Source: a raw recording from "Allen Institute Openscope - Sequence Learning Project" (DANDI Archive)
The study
Head-fixed mice on a running wheel passively watch three 2 s natural movie clips (A, B, C) while two-photon microscopy images four visual cortical areas at two depths each. It asks whether cortical neurons come to predict a trained A-B-C sequence, and whether any such prediction is common to several areas.

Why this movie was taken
It is one of many recordings, an excerpt starting 33 min into a random-order session with no earlier training on record; nobody chose it for its content. Awake female mouse, 126 days, Cux2-CreERT2;Camk2a-tTA;Ai93; anteromedial visual cortex (AM), 177 µm deep. GCaMP6f in upper-layer excitatory neurons brightens when a cell fires. Left: fluorescence; right: same field, dF/F against each pixel's median in this clip, 0 to +92%; flickering speckle is noise. 142 frames over 59.32 s, about 0.42 s apart, each averaging 4 raw frames; motion-corrected, smoothed; 1.21 µm per pixel. Stimuli change about every 2 s. Onsets (s): A 0.8, 4.8, 14.8, 16.8, 24.8, 32.9, 36.9, 42.9, 44.9, 46.9; B 56.9 (and -1.2); C 2.8, 6.8, 10.8, 12.8, 20.8, 40.9, 58.9; grey at the other steps, including 26.8-30.9 and 48.9-54.9. The mouse runs throughout (3 s means 29-71 cm/s).

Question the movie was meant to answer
Which cells, if any, change brightness, when, and does this relate to the clips, grey screen or running?

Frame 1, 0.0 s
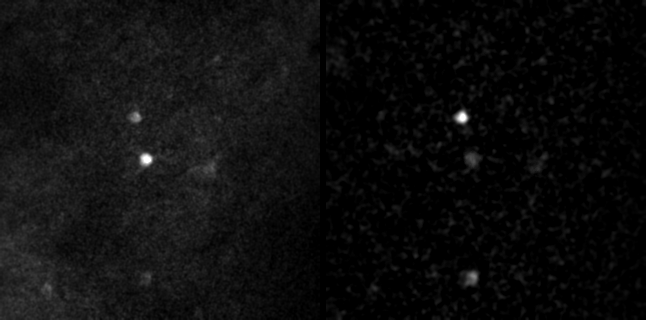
The layer 2/3 excitatory neurons of AM, a higher visual area, receive drive from primary visual cortex and other areas, and locomotion and arousal modulate their responses in mouse visual cortex generally. When one of these cells spikes, calcium enters its soma and binds GCaMP6f. The sensor brightens within tens to hundreds of milliseconds and dims over roughly a second, so at 0.42 s per frame we see bursts of firing rather than single spikes. With clips in random order and no earlier training on record, this excerpt can show links to a clip, grey screen or running, but not a learned A-B-C prediction.

At this moment, 1.2 s into clip B with the mouse running, activity is sparse. One small soma in the upper middle of the field stands far above its own median, so it has probably just fired a burst. The neuron just below it is the brightest in raw fluorescence but only modestly above its median, suggesting a persistently high baseline from sustained firing or strong sensor expression. A third soma farther down is moderately raised, and a fourth to the side barely so. The rest of the field stays near baseline, which does not prove those cells silent. One frame cannot tie any of this to clip B.

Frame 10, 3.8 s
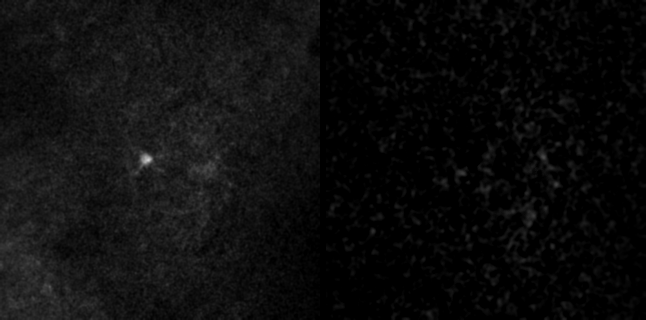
Activity passes from cell to cell in brief, sparse bursts. The upper-middle and lower somata return to baseline by 0.8 s, a fast decline that fits short bursts already ending at 0.0 s. The bright neuron dims in steps yet stays the brightest cell in raw fluorescence with no visible rise above its median, supporting a high baseline with some earlier firing on top.

During clip A, a soma near the upper right edge begins to brighten around 0.8 s, stands out at 1.3-1.7 s, falls to about half by 2.1 s, holds there to 2.9 s and is nearly gone by 3.4 s. Its rise starts so close to clip onset that, with 0.4 s frames, a visual response cannot be separated from firing that began earlier. An upper-left corner cell flashes at 1.7 s and a lower-left one at 2.5 s, so the cells do not fire together.

As clip C begins, the soma just below the brightest neuron rises modestly at 2.9 s. By 3.8 s no soma stands out, but a faint rise follows fine processes and a small spot around a blurred body to the right of the brightest neuron. This is probably calcium entering that cell's dendrites, since the tissue shifts by only a fraction of a micrometre. Running continues throughout, so it alone does not explain these separate timings.

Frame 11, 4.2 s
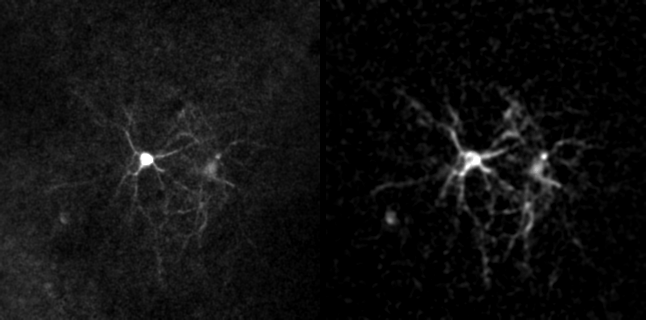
The brightest neuron fires what is probably a strong burst, and calcium rises through its soma and dendritic tree within one 0.42 s frame. At 3.8 s only its soma was visible; now branches radiate more than 100 µm from it. Action potentials invading the dendrites and opening voltage-gated calcium channels would explain so fast and widespread a rise, though dendritic spikes could contribute and the frame is too slow to show which compartment led. So large a jump shows that this cell's high baseline had not saturated its GCaMP6f.

To its right, a blurrier body with a bright spot and its own processes also brightens strongly, probably a second neuron partly out of focus, and a small soma to the lower left rises modestly. The right-hand cell's spot and processes were already faintly raised at 3.8 s, when the brightest neuron was not, so the right-hand cell may have started first.

This comes 1.4 s into clip C, before A begins; one occurrence cannot establish a link to the clip.

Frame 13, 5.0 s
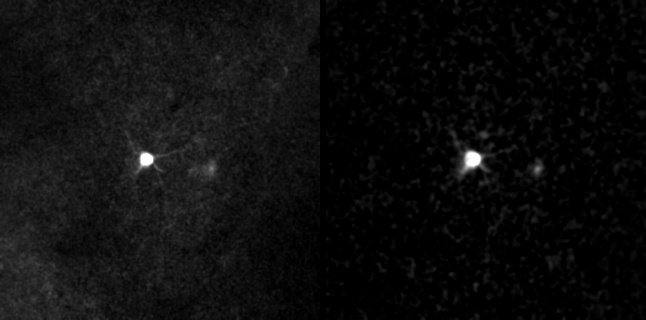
The brightest neuron clears calcium from its dendrites while its soma stays loaded, so the burst is probably ending. By 4.6 s its fine outer branches have dimmed, though the thicker proximal dendrites and one long descending branch remain; by 5.0 s only short stubs rise above baseline. Thin dendrites have much membrane for their volume, so pumps and exchangers can empty them quickly, while the bulkier soma fills and clears more slowly. The soma fits this: its uneven signal at 4.2 s becomes uniformly strong at 4.6 s. Further spikes or calcium reaching sensor in the nucleus could add to that late rise.

The right-hand body loses its bright spot and process by 4.6 s, as does the looping web below it, so some branches at 4.2 s may belong to that cell rather than the brightest neuron. The small lower-left soma also returns to baseline. Dendritic decline precedes clip A at 4.8 s, so A did not trigger it.

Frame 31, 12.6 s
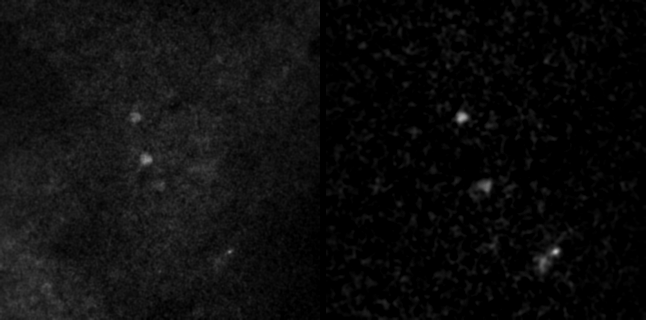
The brightest neuron winds down from its burst over seconds. Its dendritic signal is gone by 6.3 s, and its soma falls from strongly raised to faint by 7.6 s. Its raw fluorescence keeps dropping through 12.6 s, below its own usual level, so part of its "high baseline" is probably sustained firing rather than sensor expression alone. It does not burst again during the C showings at 6.8 and 10.8 s, so C does not reliably drive it.

Other cells take turns. The upper-left corner cell flashes at 5.9 s, 1.1 s into A, close to its timing at 1.7 s, and the upper-right soma follows at 6.7-7.2 s as A ends. The soma just below the brightest neuron is raised during both C showings (6.7-7.6 and 11.4-12.6 s) and not in the grey between, which suggests a C preference, although its first rise begins about at the clip change. The right-hand body bursts again by 8.4 s, still in C, filling its processes, while its neighbour is silent. A lower-left cell is active in grey at 9.7-10.1 s. A compact spot beside a dimmer body, perhaps a dendrite and its soma, starts by 10.5 s, before C, and is strong by 10.9 s; the spot fades first. The upper-middle soma fires at 11.8 s, together with a cell toward the upper right, and is fading by 12.6 s.

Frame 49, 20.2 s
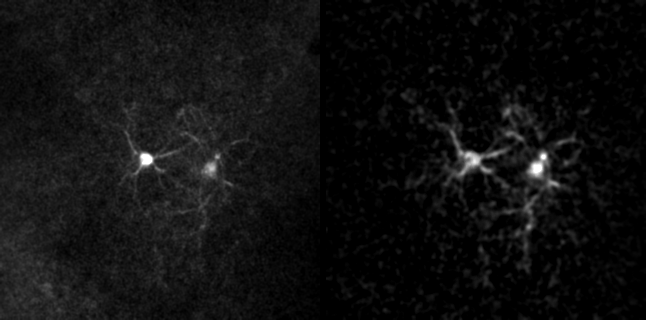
The brightest neuron fires again after its quietest stretch, and its right-hand neighbour takes a turn between two of its bursts. At 18.5 s, 1.7 s into A and before grey begins at 18.8 s, calcium fills its proximal dendrites and, more weakly, its soma. This short burst has almost cleared by 19.4 s. The right-hand body then fires: its spot and processes are faint at 19.4 s and strongly loaded at 19.8 s, while the brightest neuron is silent, so the looping web below belongs to the right-hand cell. Only at 20.2 s does the brightest neuron load its tree again. An order of brightest, right-hand, brightest does not fit one cell simply driving the other. Shared or recurrent input is possible, and so is chance. The bursts start late in A and in grey, which further weakens any C link.

The soma below the brightest neuron stays raised through 13.5 s, into a second C, and is at baseline by 13.9 s, so it follows C only part of the way. Clip A gains support: the upper-left corner cell is active at 16.0 and 17.7 s, 1.2 and 0.9 s into two successive A showings, close to its timing at 1.7 and 5.9 s. The upper-right soma is active from 16.8 to 18.5 s, across both showings with looser timing.

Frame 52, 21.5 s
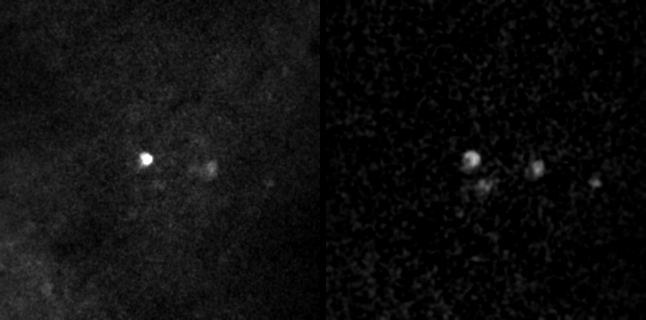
The paired burst ends, and both neurons clear calcium from their dendrites before their somata, as after 4.2 s. By 20.6 s the right-hand cell has lost its bright spot and most of the web below it, and its soma is already fading. The brightest neuron, which fired 0.4 s later, keeps its proximal dendrites while its soma reaches its strongest rise, probably from late spikes or slower somatic filling. By 21.0 s only dendritic stubs remain, and both somata are dimming by 21.5 s. The decline begins before clip C at 20.8 s, so C did not end the burst.

At 21.5 s, 0.7 s into C, the soma just below the brightest neuron rises clearly, as it did around earlier C showings, which supports its C preference. A small cell farther right also brightens.

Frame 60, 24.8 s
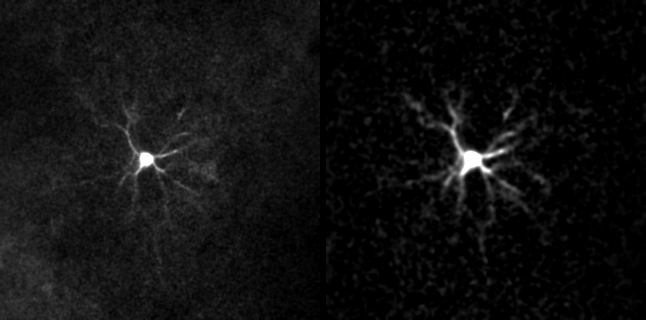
The brightest neuron fires another strong burst, this time without its right-hand neighbour. Its soma is back at its median by 22.7 s and quiet at 23.6 s. By 24.4 s calcium fills its soma patchily and reaches well out along its dendrites. By 24.8 s both are brighter and the soma is uniformly loaded, so firing probably continued, with calcium also reaching the sensor in the nucleus. The right-hand cell, slower to clear after a small renewed rise at 22.3 s and near baseline by 23.6 s, does not visibly rise. The earlier co-firing is therefore not obligatory, and these branches can be assigned to the brightest neuron alone.

The burst starts during grey, before A at 24.8 s, so A did not trigger it. Its bursts have now begun in C, late in A and twice in grey, so internally driven input seems more likely than a clip response. The upper-middle soma flashes at 24.4 s and is no longer distinct at 24.8 s. The soma below the brightest neuron stays raised through 22.7 s and fades as C ends, supporting its C preference.

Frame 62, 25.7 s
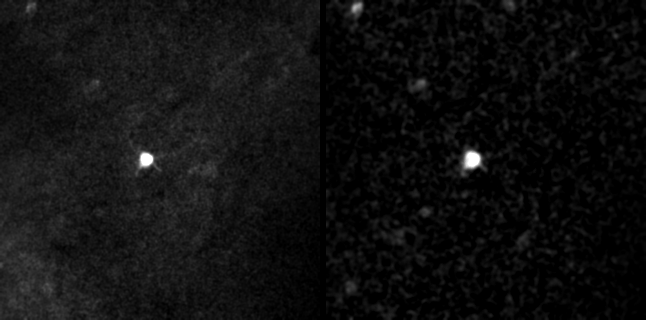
The brightest neuron's burst winds down in the same order as the earlier ones. Its outer dendrites lose their calcium by 25.2 s, leaving proximal stretches that shrink to stubs by 25.7 s, while its soma stays strongly loaded. This fits rapid extrusion from thin branches once firing drops. The earlier bursts ended the same way under different stimuli, so the decline need not reflect clip A, even though A begins at 24.8 s.

The upper-left corner cell gives the better evidence for A. It is not raised at 25.2 s but clearly active at 25.7 s, 0.9 s into the clip, so it has now fired 0.9-1.2 s into all five A showings. It probably responds to a particular moment in A rather than to its onset; in other recordings nearly all neurons in V1 and in AM and neighbouring PM fire at particular segments of a movie [PMC10619982]. A weaker soma up and to the left of the brightest neuron also rises at 25.7 s, with fainter rises at the top edge and lower left. Shared drive from A is possible, but these need repeats.

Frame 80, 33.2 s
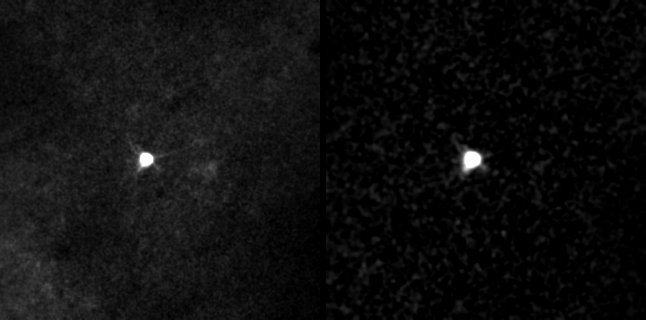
The brightest neuron fires twice more, both times in grey, and its right-hand neighbour again fires between the two bursts. The brightest soma drains from 26.9 to 28.2 s, and by 29.4 s, still in grey, no cell stands out although the mouse keeps running. At 29.9 s its soma and whole dendritic tree are loaded without any clip having started, which strengthens the case for internally driven input. Only stubs remain by 30.7 s. The right-hand neuron then bursts at 31.1 s, its spot and processes ahead of its soma, which peaks at 31.6 s. At 32.4 s the brightest neuron reloads its dendrites, 0.5 s before A at 32.9 s, so A did not trigger this burst either; by 33.2 s the dendrites are nearly empty and the soma is full.

The order and spacing resemble 18.5-20.2 s, with steps of about a second or less. These are far slower than a single synaptic delay, so slow shared or recurrent drive is more plausible than a direct connection, and chance remains possible.

At 26.5-26.9 s, as A gives way to grey, the upper-right soma is active, the same late phase as at 6.7 s. The soma below the brightest neuron also rises faintly at 26.9 s, so its C preference is not exclusive.

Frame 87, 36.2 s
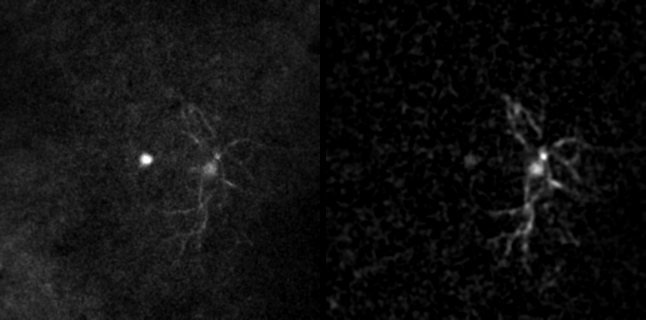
The right-hand neuron again fires a strong burst alone, as at 8.4 s, showing that it does not need its bright neighbour to recruit it. Between 35.8 and 36.2 s, calcium appears in its soma, bright spot and branching dendrites, including the lower web. Its neighbour has already lost its dendritic signal by 33.7 s and its soma drains to near its median, so their earlier pairing may reflect occasional shared input. This burst comes 1.3 s into grey and before A at 36.9 s, which suggests internal drive, though a delayed effect of the preceding A cannot be excluded.

Clip A gains support from other cells. The upper-left corner cell rises again at 33.7-34.1 s, 0.8-1.2 s into A, its sixth response in six showings. A soma up and left of the brightest neuron, probably the one raised at 25.7 s, also brightens at 33.7 s. A second upper-right soma, about 25 µm outward of the one active earlier, follows at 34.1-34.9 s, while that earlier soma stays silent, so A does not recruit the same companions every time. The small lower-left soma that rose at 4.2 s fires at 34.5-34.9 s.

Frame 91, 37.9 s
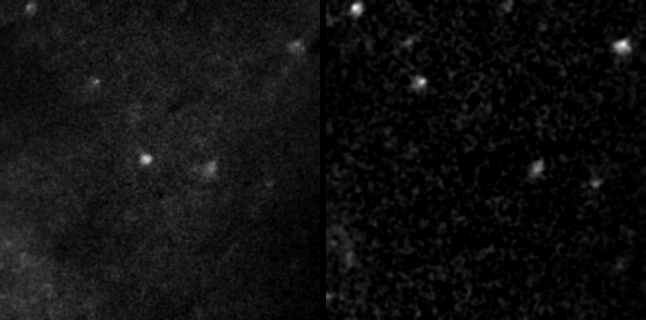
Clip A now recruits its followers while the right-hand neuron's solo burst dies away. That neuron's soma peaks at 36.6 s as its dendrites are already dimming. By 37.0 s almost only the soma is loaded, and it fades through 37.9 s. This repeats the dendrites-first clearance, and it starts before A at 36.9 s.

The outer upper-right soma, the one that joined at 34.1 s, brightens by 37.4 s and strengthens. By 37.9 s, 1.0 s into A, the upper-left corner cell and the soma up and left of the brightest neuron are clearly active. The corner cell has now fired in all seven A showings, the other soma in the last three. The corner cell has done this after B, C, A and grey, so it probably follows something in A's own content, arriving about a second in, rather than the preceding stimulus.

A left-edge cell is already raised at 37.0 s, too close to onset to credit to A. The brightest neuron stays quiet, so A does not drive it reliably.

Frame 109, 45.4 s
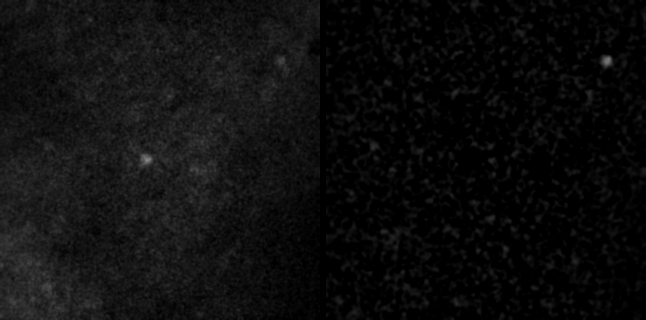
Clip A recruits the upper-left corner cell again, but not its recent companions. The group active at 37.9 s has largely drained by 39.1 s, and no soma stands out in grey at 40.4 s despite continued running. The corner cell then fires strongly at 43.8 s, 0.9 s into A, and is fading at 44.2 s; its silence at 45.4 s, 0.5 s into the next A, fits its usual latency. The outer upper-right soma and the soma up and left of the brightest neuron stay near baseline, so their recruitment looks probabilistic.

The inner upper-right soma, the one active in the first half of the recording, fires as A ends at 38.7 s. It then starts again by 42.5 s, still in C, and stays active through 43.8 s, dips at 44.2 s and recovers by 44.6 s. It often fires with A but is not locked to its onset.

At 41.7 s, 0.8 s into C, the upper-middle soma fires strongly, though it has also fired in B and grey. The soma below the brightest neuron rises only weakly at 41.2 s, as it also does in grey at 39.1 s; the brighter spot at 41.7 s lies just beyond it and may be another cell or a process. The brightest neuron stays quiet.

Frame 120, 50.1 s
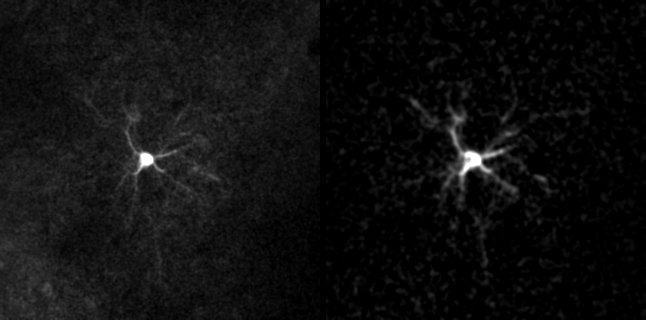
The brightest neuron breaks a long quiet spell with a large burst in grey, further strengthening the case for internally driven input. Its soma is near its median at 49.2 s, but at 49.6 s, 0.7 s into grey, calcium fills much of its dendritic tree, and by 50.1 s its soma is fully loaded too. A response to A ending is possible but not reliable, since the neuron did not burst within 2 s of A ending at 26.8, 34.9 or 38.9 s. The right-hand body does not join in by 50.1 s. The upper-middle soma just above fires first, at 49.2 s, peaks at 49.6 s and is still visible at 50.1 s; one such sequence does not show that it drives its neighbour.

Clip A recruits the upper-left corner cell twice more. It gives its strongest response at 45.9 s, 1.0 s into A, has cleared by 47.1 s as the next A begins, and is active again at 48.0 s, 1.1 s into it. Back-to-back A clips therefore do not silence it. The outer upper-right soma and another cell with a short process join only in the first of these, at 45.9-46.7 s, supporting probabilistic recruitment. The inner upper-right soma peaks at 48.8 s, again as A ends.

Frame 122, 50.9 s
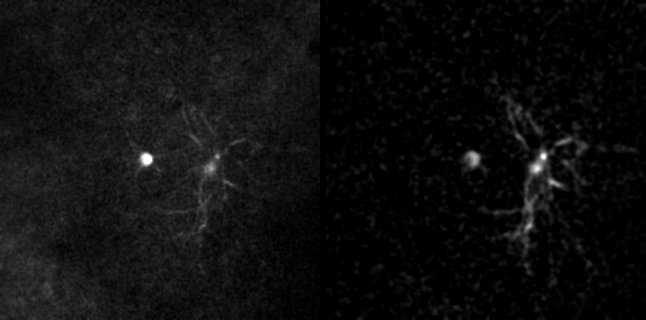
The right-hand neuron follows its bright neighbour into a burst just as the neighbour stops firing. At 50.5 s its dendrites are already loaded while its soma is only a faint ring; by 50.9 s the soma and bright spot have caught up. The dendrites also led at 31.1 s. Thin branches gain calcium concentration faster than a bulky soma, though dendritic input or spikes could have led. The burst begins about 0.9 s after the neighbour's at 49.6 s, and the same order appeared at 18.5-19.8 and 29.9-31.1 s. Such lags are far too long for a single synaptic delay, the right-hand cell may have led at 4.2 s, and each has fired alone, so occasional shared or recurrent drive still fits best. This is its fourth burst in grey, after 19.8, 31.1 and 36.2 s, a tentative grey bias given its bursts in C at 4.2 and 8.4 s.

The bright neuron loses nearly all dendritic calcium by 50.5 s, and its soma falls straight away, sooner than after its other strong bursts, probably because this burst was briefer.

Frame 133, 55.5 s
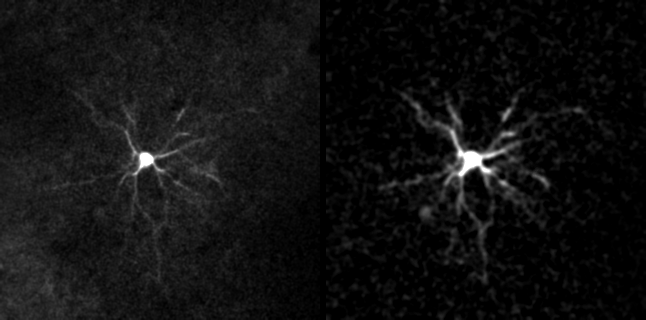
The brightest neuron fires another strong burst deep in grey, the clearest evidence so far for internally driven input. Both neurons first drain from the last pair of bursts: their dendrites are empty by 51.7 s, the brightest soma reaches its median by 52.6 s, and the right-hand soma lingers faintly until about 53.0 s. No cell stands out at 53.9-54.7 s, although the mouse keeps running, so running alone does not trigger firing. The brightest soma's raw fluorescence also keeps falling, as before 12.6 s, again suggesting that ongoing firing partly maintains its high baseline.

The burst begins at 55.1 s with a faint rise along the dendrites and around the soma, and by 55.5 s calcium fills the soma and most of the tree. Grey has been on for over 6 s and B comes only at 56.9 s, so neither a clip onset nor a recent clip ending explains this burst. Its right-hand neighbour does not join in. A small soma to the lower left rises modestly. It is not the one that rose at 4.2 s but another cell some 45 µm closer, which also rose weakly with the 24.4 s burst; it has been active without the brightest neuron too, so shared input is only a guess.

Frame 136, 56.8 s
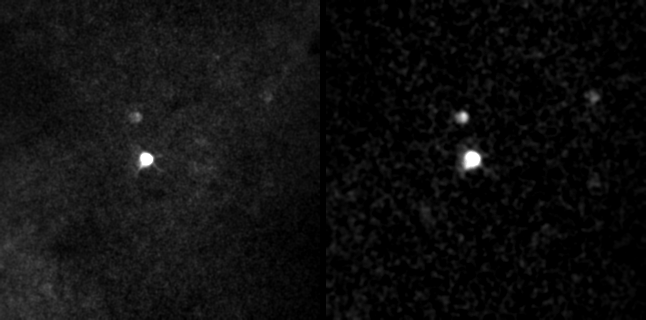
The brightest neuron's grey-screen burst ends on its own, before any new clip could have stopped it. Its proximal dendrites stay loaded through 56.0 s while the distal ones and the long descending branch dim. Only stubs remain by 56.4 s, and a rounded, still strongly loaded soma by 56.8 s. This repeats the dendrites-first clearance. The persistently full soma contrasts with its quick fall after 50.1 s, so this burst probably contained more spikes. The right-hand neuron has not joined 1.7 s after the burst began, beyond its usual lag of about 1 s, so recruitment is optional. The small lower-left soma is fading by 56.4 s.

The upper-middle soma, just above the brightest neuron, now fires, with a weaker rise in a cell toward the upper right; the same two were active together at 11.8 s, in C. Both appear at 56.8 s, too close to B's onset at 56.9 s to credit to the clip. The upper-middle cell led its neighbour at 49.2 s but follows it here, which weakens the idea that it drives that neighbour.

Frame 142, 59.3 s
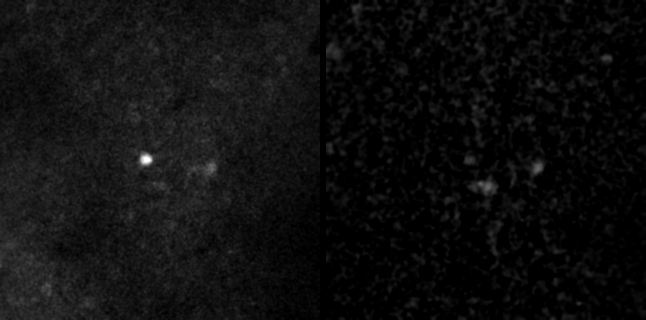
The right-hand neuron bursts alone early in clip B, which weakens its tentative grey bias. Calcium fills its bright spot and dendritic tree by 57.6 s, 0.7 s into B, while its soma is only moderately raised; the soma catches up by 58.1 s. By 58.5 s the dendrites have emptied and the soma is fading, the same dendrites-first order at entry and exit. A response to B is possible, but this cell was only barely raised 1.2 s into B at 0.0 s and has fired in C and grey. Its neighbour's burst began 2.5 s earlier and was only draining, a longer lag than before, so recruitment by it seems unlikely.

The upper-middle soma peaks at 57.2-57.6 s and clears by 58.9 s. It was also raised in B at 0.0 s, but this firing began around onset, so a B link is unproven. At 58.9 s, as B gives way to C, the upper-left corner cell rises moderately, its one distinct rise outside A, so its A preference is strong but not absolute.

At 59.3 s the soma below the brightest neuron rises, 0.4 s into C, further supporting its C preference.

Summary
Upper-layer excitatory neurons in AM fire sparsely and in turn, each in brief bursts that GCaMP6f reports as calcium rises. Two neurons dominate. The brightest sends calcium through its soma and dendritic tree in bursts beginning at 4.2, 18.5, 20.2, 24.4, 29.9, 32.4, 49.6 and 55.1 s. Its right-hand neighbour fires with or just before it at 4.2 s, about a second after it at 19.8, 31.1 and 50.5 s, and alone at 8.4, 36.2 and 57.6 s, so each can fire without the other. Dendrites repeatedly lose calcium before somata, as expected if thin branches clear faster. The brightest soma also dims below its usual level by 12.6 s, so sustained firing probably supports part of its high baseline. A smaller group, led by the upper-left corner cell, fires during clip A, and one soma below the brightest neuron favours clip C. Between bursts the field falls quiet, at 29.4, 40.4 and 53.9-54.7 s, while the mouse keeps running.

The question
Yes for a few cells. The upper-left corner cell responds in all ten A showings, about 0.8-1.2 s after onset (1.7, 5.9, 16.0, 17.7, 25.7, 33.7, 37.9, 43.8, 45.9 and 48.0 s). Its only other distinct rise is at 58.9 s, between B and C. Its companions are less reliable: the inner upper-right soma fires around most A showings, often as the clip ends, but also in C at 42.5 s; an outer upper-right soma joins only at 34.1, 37.4-37.9 and 46.3 s. The soma below the brightest neuron is raised around every C showing (2.9, 6.7-7.6, 11.4-13.5, 21.5-22.7, weakly 41.2, and 59.3 s), with weaker rises in grey at 26.9 and 39.1 s. The brightest neuron follows no clip; six of its eight bursts begin in grey, which fills about 40% of the time, so internal drive is likely but a grey preference is unproven. B has too few showings. Running never stops, so it is not sufficient for firing. The brightest neuron's long silences came at both fast and slow running, and its activity does not track speed in 3 s averages, but running's full effect cannot be tested. Learned prediction cannot be assessed.

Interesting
First, the right-hand neuron's dendrites load before its soma at 31.1, 50.5 and 57.6 s. Small branch volume probably explains this, since a higher surface-to-volume ratio speeds calcium rise and decay in neocortical spines and dendrites [PMC2034355], but dendritic spikes could lead; confidence in the order is fairly high, in the mechanism low. Imaging one neuron at 100 Hz or faster, with somatic recording, would separate them.

Second, the two neurons twice alternate, brightest, right-hand, brightest, at 18.5-19.8-20.2 and 29.9-31.1-32.4 s, and the right-hand neuron follows once more at 50.5 s, though not after 24.4 s and only 2.5 s after 55.1 s. Lags near a second are too long for one synapse and suggest slow shared or recurrent input. Confidence is low with so few events. Cross-correlation over the full session against shuffled times, then paired recording or single-cell photostimulation, would test it.

Third, the corner cell waits about a second into A whatever came before, so it probably responds to a particular moment in the clip, as nearly all V1 and AM-PM neurons do with longer movies [PMC10619982]. Confidence is fairly high. Shifting, trimming or reversing the clip should move or abolish the response if content drives it, and eye tracking would check whether gaze contributes.

